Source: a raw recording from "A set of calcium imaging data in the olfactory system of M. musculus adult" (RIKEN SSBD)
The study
The authors use in vivo two-photon GCaMP imaging of sensory neurons, their axon terminals in glomeruli, and mitral/tufted cells, to compare activity during nasal airflow (natural breathing, artificial sniffing or continuous flow) and during odors at several dilutions.

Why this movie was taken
It is one trial of a series pairing benzaldehyde or valeraldehyde (1:100) with periodic or continuous airflow. This one is valeraldehyde with continuous airflow in place of sniff pulses (inferred from labels; the odor itself may be pulsed). The signal is thought to come from mitral/tufted dendrites in glomeruli (inferred); GCaMP variant not recorded. Both panels show the same 509 x 24 µm strip, 0.66 µm per displayed pixel. Top: gray fluorescence, lightly smoothed. Bottom: dF/F against the mean of 47-52 s, 4 µm blur: black no change, red +30%, yellow +80%, white +150% or more, blue -25%, cyan -50%. 207 frames, 0.106 s apart, each the mean of 3 scans, cover 47.0-68.8 s of a 76 s recording. Odor onset is not recorded; about 54 s is inferred from other trials in the series. No motion or bleaching correction; detector offset not subtracted.

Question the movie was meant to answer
Does fluorescence in this strip change around the odor period under continuous airflow, and if so where, when and in which direction?

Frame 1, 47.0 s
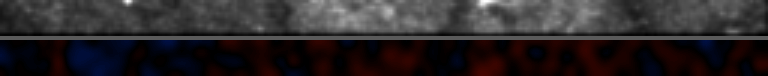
The strip crosses several glomeruli of the mouse olfactory bulb, where the axons of sensory neurons sharing one odorant receptor converge onto mitral and tufted cell dendrites. GCaMP, thought to be in those dendrites, brightens as calcium enters during synaptic excitation and spiking. The brighter, mottled patches are probably individual glomeruli packed with labelled dendritic tufts, and the dim gaps between them the periglomerular borders; the few very bright spots could be thick dendrites or small somata.

Normally each inhalation delivers odor in a pulse, and some sensory neurons also respond to airflow itself, so the glomerular input follows the sniff. Local periglomerular and short-axon cell circuits then shape the output, and inhibition can push mitral/tufted calcium below rest. Here steady flow replaces the sniffs, which tests how valeraldehyde drives these cells without that rhythm.

The tissue is now at rest, about 7 s before the inferred odor onset. Calcium lies close to its baseline mean: one patch in the dimmer tissue is slightly below it and the brighter glomeruli are slightly above. These weak differences could be spontaneous or airflow-driven activity, but noise or slight brain motion could produce them too. Resting brightness alone does not show which glomeruli are more active, since it also depends on GCaMP expression and dendrite density.

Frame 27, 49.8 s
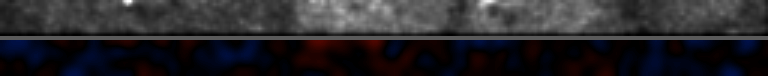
The mitral/tufted dendrites stay at rest, and no glomerulus holds a calcium change over these three seconds. The weak dip in the dimmer tissue at 47.0 s is gone within about a second. The slight excess in the brighter glomeruli does not last either: the one beside the very bright process falls just below its mean around 48.0-48.4 s, then returns to it. This weakens the earlier idea that those differences were activity particular to certain glomeruli.

Calcium could wander this way with spontaneous spiking or background synaptic input, but the deviations are small, patchy and alike in glomeruli and borders, so photon noise and slight brain motion explain them as well. Because these frames help define the baseline, values near zero are partly built in; the lack of steady drift is more telling. If the continuous flow is already on, which is not recorded, it is not visibly ramping glomerular output up or down. A later odor response must stand clear of this flicker and persist across frames.

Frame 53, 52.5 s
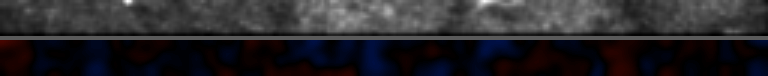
The mitral/tufted dendrites are still at rest, with no glomerulus holding a rise or fall in calcium. The broadest excursion is a weak dip at about 52.1 s, spanning the glomerulus beside the very bright process and the dimmer tissue past its border. By 52.5 s it has broken up into small patches on either side of baseline.

A brief wave of periglomerular inhibition or a pause in spontaneous firing could lower calcium this way. However, the dip crosses a glomerular border, is no deeper than other flicker, and follows a similarly weak, short-lived rise in the border tissue at 51.6 s, so noise or slight brain motion is the likelier cause.

The last two time points fall after the baseline window, so their closeness to zero is no longer built in. Resting output therefore looks stable just before the inferred odor onset, with no sign yet of valeraldehyde-driven excitation or suppression.

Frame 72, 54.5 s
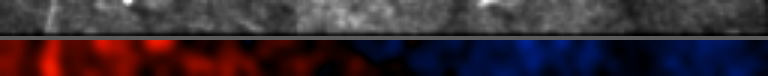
The mitral/tufted dendrites have begun to diverge, most likely because valeraldehyde has arrived. Calcium is still within its resting flicker at 54.4 s, then at 54.5 s rises by about 10-15% on average across the dim tissue on the far side of the brightest glomerulus from the very bright process. It is strongest in a thin process, only faintly visible before, probably a dendrite whose calcium rises through receptor-neuron excitation and spiking. Brain motion could bring a process into focus, but the rise also covers much of the surrounding tissue while the tissue stays put sideways to within a few tenths of a micrometre.

The glomerulus beside the very bright process falls to about 7% below baseline at 54.5 s, as the dimmer tissue beyond also falls. Its values since 53.6 s are slightly low but no lower than resting flicker, so the clear dip coincides with the excitation elsewhere. Periglomerular, short-axon or granule cell inhibition could do this. A repeat trial shows a similar dip in the same glomerulus at its own response onset, which makes chance focus drift a weaker explanation.

The broad rise suggests that this dim tissue is responsive glomerular neuropil, not merely border as first supposed.

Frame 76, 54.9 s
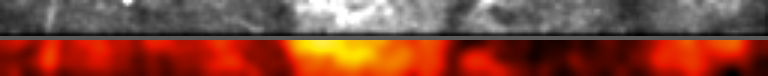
The glomeruli are now responding in turn, consistent with valeraldehyde recruiting them at different latencies despite steady airflow. The early-responding dim tissue and its thin process peak near 54.7 s, then lose much of their calcium signal by 54.9 s. Meanwhile the brightest glomerulus, barely above rest at 54.6 s, climbs to about +80% in places, with a sharp edge at its border that favours glomerulus-specific excitation over brain motion.

Differences in receptor sensitivity, and in how quickly local inhibition is overcome, could set this order. The early fall probably reflects feedback inhibition or reduced sensory input, although a small focus shift could help dim the thin process.

The glomerulus beside the very bright process stays suppressed through 54.8 s, except for a rising patch at its edge, then returns to near or slightly above baseline. The tissue beyond it switches from a dip to clear excitation, so it too is probably responsive glomerular neuropil, and its earlier suppression was only transient.

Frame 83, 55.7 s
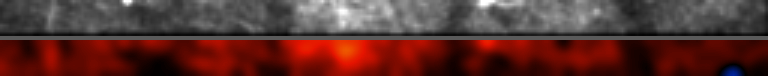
The glomeruli are coming down from their first response, but not together. The brightest one peaks around 54.9-55.0 s at about +55% on average, makes a small second rise at 55.5 s and is down to about +22% by 55.7 s. The responsive tissue beyond the very bright process's glomerulus fades with a shoulder at 55.3-55.4 s. Adapting receptor input and growing periglomerular inhibition could both cut the drive, while calcium clearance and GCaMP kinetics smooth the decay.

The early-responding dim tissue is excited again. In the part farthest from the brightest glomerulus, calcium falls to about +13% at 55.0 s, climbs to about +44% at 55.4 s and is back at +13% by 55.7 s, with its thin process brightest at 55.5 s. The two peaks are about 0.6 s apart. The glomerulus beside the very bright process does the opposite, nearing baseline at 55.4 s and recovering by 55.7 s.

This opposition fits excitation paired with lateral inhibition, but a glomerulus driven half a cycle late would look the same. No such rhythm was present at rest, so it belongs to the odor period. The artificial sniffs in this series' periodic trials also come every 0.6 s, so odor delivered in pulses at that pace is a good candidate. Breathing-gated odor is another, and two cycles cannot separate them.

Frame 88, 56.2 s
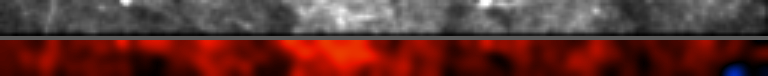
The glomeruli go through a third cycle in much the same order, and its speed suits a fast calcium signal. The far part of the early-responding dim tissue peaks at 55.9-56.0 s at about +41% on average, up to about +60% in places, and is back near +13% by 56.2 s. Such a fall is quick but within reach of fast indicators: in mouse cortex, one Thy1-GCaMP6f line has a half-decay of about 140 ms (PMC4177405), though the variant used here is not recorded.

Several thin processes brighten together near the peak, as dendrites sharing the same excitation would. The very bright process shrinks while its own glomerulus is at its trough, then recovers with it, so changing calcium around it may explain this better than a shared focus change. The tissue has begun to creep sideways, by roughly half a micrometre so far, but in one direction rather than back and forth with the cycles. A rhythmic shift in depth is harder to exclude.

The brightest glomerulus dips at 55.8-55.9 s, rebounds to about +29% at 56.1 s and stays partly elevated, about 0.15 s behind the dim tissue. No comparable swings appeared before the odor, so pulsed odor drive with a different delay in each glomerulus fits best.

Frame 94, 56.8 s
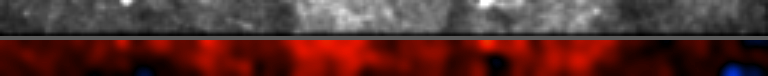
The glomeruli pass through a fourth cycle in the same order, so a repeating event is still pacing the signal about every 0.6 s. The far part of the early-responding dim tissue rises at 56.4 s, peaks near 56.5 s at about +36% on average, up to roughly +55-60% in places, and is close to rest by 56.8 s. The brightest glomerulus falls to about +9% at 56.4 s, then peaks about 0.2 s after the dim tissue, at 56.7 s. The centre of the glomerulus beside the very bright process dips while the dim tissue peaks, then recovers to about +17% by 56.8 s, half a cycle behind.

Odor pulses reaching receptors at this pace could drive each glomerulus at its own phase. The regular interval, close to that of the artificial sniffs used in other trials of this series, favours a timed odor source over breathing, though respiration was not recorded. Mitral and tufted cells can follow odor pulses at this pace and much faster in other mouse recordings (PMC9145232).

Thin processes brighten at 56.5-56.6 s, just as their surroundings are excited, so shared calcium can account for them. The tissue is still creeping slowly, about 0.7 µm from its resting position, which can alter which small structures are seen but does not reverse with each cycle.

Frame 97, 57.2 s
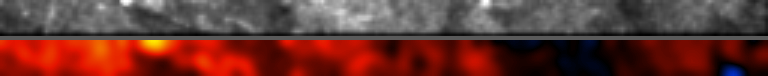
The glomeruli enter a fifth cycle, with the early-responding dim tissue leading again. Its far part turns upward at 56.9 s, jumps at 57.1 s and reaches about +31% on average at 57.2 s, about 0.6 s after its last peak. The strongest rise is in a small patch next to a small bright structure, at about +60% on average and near +80% at its centre. Thin processes brighten at the same time, as dendrites of the excited cells would.

The glomerulus beside the very bright process loses its signal over about 0.3 s, from about +17% on average to roughly rest, with patches just below. Its fall and the dim tissue's rise begin in the same frame, at 56.9 s. Inhibition from the dim tissue could therefore contribute, but calcium clearance after the glomerulus's own late drive has ended would look much the same.

The brightest glomerulus fades until 57.1 s and only partly recovers at 57.2 s, again lagging the dim tissue. Pulsed odor input with a glomerulus-specific delay remains the simplest account of this order.

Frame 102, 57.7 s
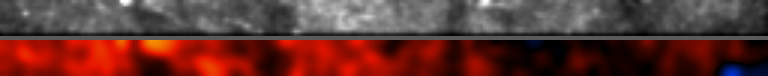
The glomeruli complete another cycle and begin a sixth, each at its own phase. The far part of the early-responding dim tissue fades to about +7% by 57.5 s. The brightest glomerulus peaks at 57.3 s, then the one beside the very bright process climbs from about rest to about +18% on average at 57.5 s, up to +30% in places, and falls again. By 57.7 s the dim tissue and brightest glomerulus are rising together.

Odor drive arriving in pulses about every 0.6 s could recruit glomeruli in this order, making the repeated dip in the last one a trough in its own rhythm rather than inhibition alone. The very bright process enlarges at that glomerulus's peak, which fits rising calcium in or around it, since it brightens with this glomerulus across cycles.

One thin process in the dim tissue is clear at 57.3 s as the surrounding signal falls, but barely visible at 57.7 s when that signal is back up. Across cycles its contrast trails the neuropil by about 0.1 s, as would happen if calcium rose and cleared later in this dendrite than in the fine tuft around it. That steady delay favours a real calcium rhythm over a shared focus change.

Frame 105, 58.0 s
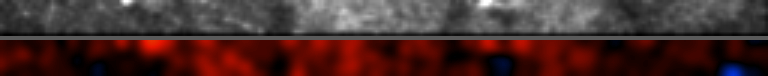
The glomeruli finish the sixth cycle, and the dim, early-responding tissue does not behave as a single unit. It peaks at 57.7-57.8 s, with the strongest signal in the small patch by the bright structure, about +60% on average and near +80% at its centre. Its part farthest from the brightest glomerulus falls clearly by 57.9 s and is near rest at 58.0 s. The part closer in holds its signal through 57.9 s, as does the brightest glomerulus, before both fade. The dim tissue may therefore contain separate glomeruli whose drive ends at different times.

The glomerulus beside the very bright process returns to about rest at 57.8 s, with patches slightly below, then recovers to about +10% as that process enlarges again. Thin processes brighten at 57.8 s, near the dim tissue's peak, as active dendrites would. A drop to near rest within 0.2 s is quick but possible for a fast calcium indicator once each odor pulse ends, so it does not by itself require movement.

A small spot in the tissue farthest beyond the very bright process stays below baseline throughout. A bright structure that sat there at rest is gone, and the tissue has crept about 1.3 µm sideways, so displacement explains this loss better than local suppression.

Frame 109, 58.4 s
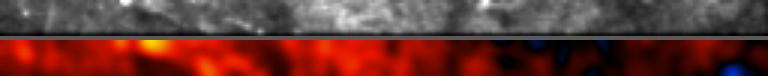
The glomeruli begin a seventh cycle, and the separate parts of the early-responding dim tissue again keep their own timing. After near-rest at 58.1 s, the part farthest from the brightest glomerulus jumps at 58.2 s, peaks at about +30% on average, near +40% in places, at 58.3 s and is already fading at 58.4 s. The part closer in and the brightest glomerulus are still elevated or rising then. Because the far part leads on both the rise and the fall, and has a sharp inner edge, it is probably a separate glomerulus that responds sooner to each odor pulse. A shorter delay could come from more sensitive receptors or weaker early inhibition.

The glomerulus beside the very bright process loses its small excess from 58.1 s and is patchily just below rest by 58.3-58.4 s, as expected near the trough of its own late cycle, with or without added inhibition.

Thin processes brighten at 58.3-58.4 s. The one in the far part is clear both at 58.0 s, when its surroundings are near rest, and at 58.4 s, when they are fading from their peak. It thus trails the neuropil slightly, so focus alone does not set the neuropil signal.

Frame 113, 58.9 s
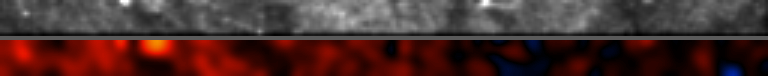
The glomeruli finish the seventh cycle in the usual order and begin an eighth. The far part of the dim tissue falls first, to about rest with patches slightly below by 58.6 s, while the brightest glomerulus peaks at 58.5 s. The glomerulus beside the very bright process peaks at 58.5-58.6 s, at about +15% on average, and nearly all are close to rest at 58.7 s. By 58.9 s the dim tissue rises again, about 0.6 s after its last onset, as that last glomerulus slips patchily below rest.

This staggered order fits odor pulses, carried in the steady flow, that drive glomeruli at different delays. The brightest glomerulus now peaks at about half of its first response, probably through receptor adaptation or inhibition.

The very bright process enlarges at 58.5 s, close to its own glomerulus's peak, as rising calcium in or around it would produce. The far part's thin process is visible at 58.6 s, when its surroundings are at rest, and hardly visible at 58.9 s, when they are elevated, again trailing the neuropil by about 0.1 s. The below-baseline spot ignores the cycle, which favours a displaced structure over rhythmic inhibition.

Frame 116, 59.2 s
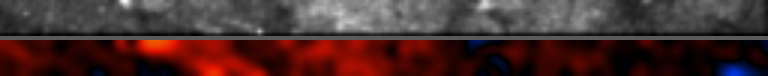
The glomeruli go through the eighth cycle with the far part of the dim tissue again leading and ending first. It peaks at 59.0 s, at about +23% on average and a little over +30% in places, and is near rest by 59.2 s. The part closer in stays elevated through 59.2 s, while the brightest glomerulus rises slowly to about +14% on average. Odor-pulse drive that ends earlier in one glomerulus than in its neighbour would give this staggered order, supporting the idea that the dim tissue holds separate units.

The small patch by the bright structure reaches about +65% on average, near +80% at its centre, at 59.0-59.1 s, then fades. The glomerulus beside the very bright process dips patchily at 58.9-59.0 s and returns only to just above rest.

The far part's thin process is clear at 59.0-59.1 s, near and just after that part's peak, and fades by 59.2 s, as calcium in a dendrite of the same cells would. The slow one-way creep of the tissue, now about 1.6 µm, may be lowering the apparent response of the far part, whose peaks are smaller than at first.

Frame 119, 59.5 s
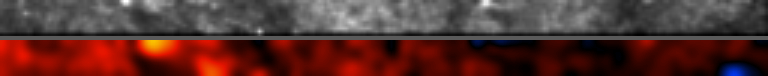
The glomeruli finish the eighth cycle and begin a ninth, again in sequence. The far part of the dim tissue stays near rest through 59.3 s, rises at 59.4 s and reaches about +21% on average at 59.5 s. The part closer in fades at 59.3-59.4 s, then rebounds, reaching about +57% on average in the patch by the bright structure. The far part therefore leads again, as expected if each odor pulse drives it with the shortest delay.

The glomerulus beside the very bright process peaks late, at about +14% on average at 59.3 s, then fades as the far part rises. The brightest glomerulus declines until 59.4 s and barely recovers, perhaps through adaptation or inhibition.

A small bright spot in the far part is sharp at 59.3 s, before the rise, and dimmer at 59.5 s, when its surroundings are brighter. It does not follow the neuropil, so a common gain or loss of focus is unlikely to be setting the rhythm, though local depth shifts cannot be excluded.

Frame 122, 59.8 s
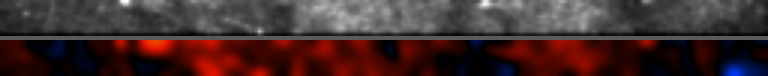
The glomeruli complete the ninth cycle, and excitation again ends first in the far part of the dim tissue. It falls from about +21% on average at 59.5 s to about +8% at 59.7 s, then to rest and patchily just below at 59.8 s. The part closer in holds its signal longer: the patch by the bright structure peaks near +75% at 59.6 s and is still clearly elevated at 59.8 s. The brightest glomerulus peaks weakly at 59.7 s, at about +18% on average, and the one beside the very bright process rises last, at 59.8 s.

Odor-pulse drive ending at different times would give this sequence. The far part's slight undershoot could be feedback inhibition after its excitation, but it is shallow enough to be flicker or a small shift of the tissue.

The near part's thin processes brighten at 59.6-59.7 s with their surroundings, as active dendrites would. The far part's thin process is still visible at 59.8 s with its surroundings at or below rest, so sharp focus does not by itself raise the neuropil signal.

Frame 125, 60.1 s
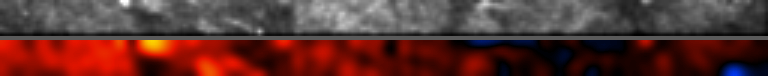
The glomeruli begin a tenth cycle, about 0.6 s after the last, so the rhythm pacing them persists. Its strength now differs between units: the far part of the dim tissue recovers from near rest at 59.9-60.0 s and reaches about +26% on average at 60.1 s, roughly half its first peak. The part closer in fades at 59.9 s, then rebounds, and its patch by the bright structure reaches about +60% at 60.1 s, as strongly as at the start. The far part's signal stops sharply at a dim gap on its inner side, supporting a separate glomerulus. Adaptation could weaken it, but the tissue has crept about 1.9 µm, so a changed sample of its neuropil could too.

The glomerulus beside the very bright process fades from 60.0 s and is patchily near or below rest by 60.1 s. Its decline begins while the far part is still weak, so the end of its own late odor drive explains it at least as well as lateral inhibition. The brightest glomerulus rises only to about +14%, perhaps through adaptation.

The near part's thin processes are faint at 59.9 s and clear at 60.1 s with its signal, while the far part's thin process is faint as its surroundings brighten. Focus therefore does not affect everything alike.

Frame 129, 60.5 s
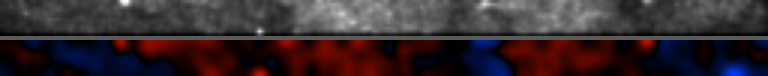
The glomeruli complete the tenth cycle in the usual order, but the trough is deeper. The far part of the dim tissue falls steadily from about +26% on average at 60.1 s to about +10% at 60.3-60.4 s, and by 60.5 s it is near rest with a broad area slightly below baseline. The part closer in lasts longer: its patch by the bright structure peaks at about +66% at 60.2 s, then fades. The brightest glomerulus follows at 60.3-60.4 s, at about +18%, and the one beside the very bright process rises last, to about +10% at 60.4-60.5 s.

The staggered decline fits an odor pulse whose effect ends at different times in each glomerulus. Feedback inhibition could carry the far part below rest, and tissue beyond the very bright process's glomerulus also slips just below baseline at 60.5 s. The tissue's position has nearly settled, so a new shift is a weaker explanation than loss of drive.

The far part's thin process is clearest at 60.2-60.3 s, while its surroundings are already falling, the same short delay as before. At 60.5 s the far part would be due to rise again within about 0.2 s if another pulse followed.

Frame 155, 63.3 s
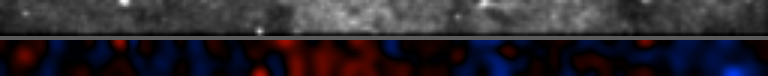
The glomeruli have lost their strong excitation, most likely because the odor pulses have stopped. The dim tissue, which had swung about every 0.6 s, makes no eleventh cycle and stays near or slightly below rest from 60.7 to 63.3 s, including the patch that had responded most. Receptor adaptation alone would probably fade more gradually, since that patch was still strong at 60.2 s.

The glomerulus beside the very bright process outlasts the rest. It stays raised by about 8-12% from 60.4 to 61.4 s, too long for one of its cycles, and returns to about rest by 61.8 s. A repeat trial shows a similar after-response in the same glomerulus, so movement is an unlikely cause. Lingering odor, slow recurrent excitation or release from inhibition could sustain it. The brightest glomerulus makes only brief, weak rises near 61.5 and 62.1 s, close to resting flicker.

The tissue beyond that late glomerulus sits about 5% below baseline from 60.9 to 62.5 s and recovers partly by 63.3 s. Modest post-odor inhibition could do this, and it too recurs in the repeat trial, but drift of the recording remains possible. The tissue itself has stopped creeping, about 1.9 µm from where it rested, so the fixed losses at small bright structures mark that displacement.

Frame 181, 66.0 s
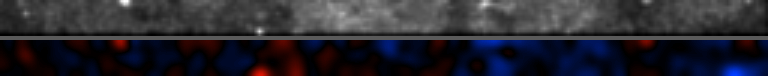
The glomeruli stay quiet, and none regains its odor-driven excitation, which supports the view that valeraldehyde has ended or cleared. The brightest glomerulus loses its mild excess after 63.7 s and settles near rest. The one beside the very bright process is weakly raised at 63.7 s and again at 65.6 s, then falls slightly below baseline by 66.0 s, so its small swings do not build into a response.

The far part of the dim tissue is mildly elevated at 64.7-65.6 s, stopping at its inner edge, and is near rest again by 66.0 s. Spontaneous or airflow-driven input to a separate glomerulus could do this, but it is far weaker than the odor response and a focus shift remains possible.

The tissue beyond the very bright process's glomerulus recovers to about rest at 64.7-65.1 s before dipping again, so bleaching alone cannot explain its earlier dips. Paired gains and losses fixed around bright landmarks probably mark a lasting small displacement of the tissue rather than sustained excitation or inhibition.

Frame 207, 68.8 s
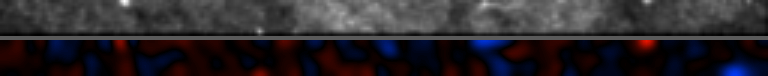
The glomeruli remain at rest, with no return of valeraldehyde-driven excitation and no sustained suppression. The far part of the dim tissue is slightly raised at 66.5 s, mostly below rest at 67.4 s and weakly raised again at 67.8-68.4 s. The brightest glomerulus and the one beside the very bright process likewise drift either side of baseline, which fits noise, slight movement or weak spontaneous input. Because the tissue returns repeatedly to rest, lasting post-odor inhibition or substantial bleaching now looks unlikely. The small fixed gains and losses persist, including the loss along the very bright process, because the tissue has settled about 1.9 µm from its starting position.

Over the whole trial, excitation began at 54.5 s and its strong phase ended around 60.5-60.7 s, in ten regular cycles 0.6 s apart. It was strongest in the dim tissue, with a larger first response in the brightest glomerulus and a half-cycle delay beside the very bright process. No such rhythm is seen before or after, so steady flow alone does not produce it. Odor pulses at the pace of the series' artificial sniffs are the likely source, although neither valve times nor respiration were recorded. The brief initial suppression beside the very bright process probably reflects inhibition, since it recurs in a repeat trial.

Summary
In olfactory glomeruli, sensory axons excite mitral/tufted dendrites while local interneurons restrain them. GCaMP, thought to be in those dendrites, reports the resulting calcium. From 47.0 to 54.4 s the glomeruli stayed near rest, with only weak, unsustained flicker and no rhythm. At 54.5 s the dim tissue brightened abruptly, followed at 54.9 s by the brightest glomerulus, at about +55% on average and +80% in places. The glomerulus beside the very bright process first dipped by about 7-9%.

The signal then ran through ten cycles, 0.6 s apart, until 60.5 s. The far part of the dim tissue led, its nearer part followed about 0.05 s later, the brightest glomerulus about 0.13 s later, and the glomerulus beside the very bright process about 0.3 s later, half a cycle. Odor delivered in pulses explains this best. The tissue also crept about 1.9 µm, mostly between 55 and 60 s, but in one direction, so sideways movement did not make the rhythm. By 60.7 s the swings had stopped. The late glomerulus stayed raised by about 10% until 61.4 s, and the tissue beyond it dipped about 5% before drifting back toward rest.

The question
Largely answered. Fluorescence clearly changes around the inferred odor period, mainly upward, from 54.5 s until 60.5-60.7 s. The frames at 54.5, 54.9 and 55.7 s show the onset and spread; 58.0 and 59.8 s show persisting, uneven excitation; 47.0 and 68.8 s show near-rest before and after. The brightest glomerulus has the largest broad first response along with the far dim tissue, while the patch by the small bright structure still averages about +65% at 60.2 s. Decreases are weaker: a first dip beside the very bright process that recurs in a repeat trial, a shallow post-odor dip in the tissue beyond, and a fixed below-baseline spot caused by displacement. Without recorded odor times, a no-odor trial or motion correction, valeraldehyde as the cause, true inhibition and exact amplitudes remain inferred.

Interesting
1. The glomeruli cycle at about 1.65 Hz despite continuous flow, but only during the response. The series' periodic-flow trials run at the same pace, and there a rhythm also appears without odor. Here removing the flow rhythm leaves rest quiet, while the odor still arrives rhythmically, probably as ten timed pulses. Breathing-gated odor is less likely because the count and interval recur across trials. I am fairly confident; recording odor concentration and respiration would settle it.

2. Each glomerulus keeps its own phase, and that phase depends on the odor. With valeraldehyde in continuous flow, the brightest glomerulus trails the far dim tissue by about 0.13 s and the tissue beyond is early, in both this trial and a repeat. With benzaldehyde the brightest is nearly in step with the far tissue and the tissue beyond falls about half a cycle behind. A common focus shift would not change order with odor, so I am fairly confident that this is neural timing. Compare sensory terminals with mitral/tufted dendrites to see whether receptors or inhibition set the delays.

3. The brightest glomerulus weakens from about +55% to +18% over the cycles while the nearby dim patch holds its strength. It also weakens in the repeat trial, which crept much less, so adaptation or periglomerular inhibition probably contributes. The far dim tissue halves here but loses only about a fifth in the repeat, so the tissue's creep may exaggerate that decline. Confidence is moderate; repeat with motion correction, and with GABA receptors blocked.

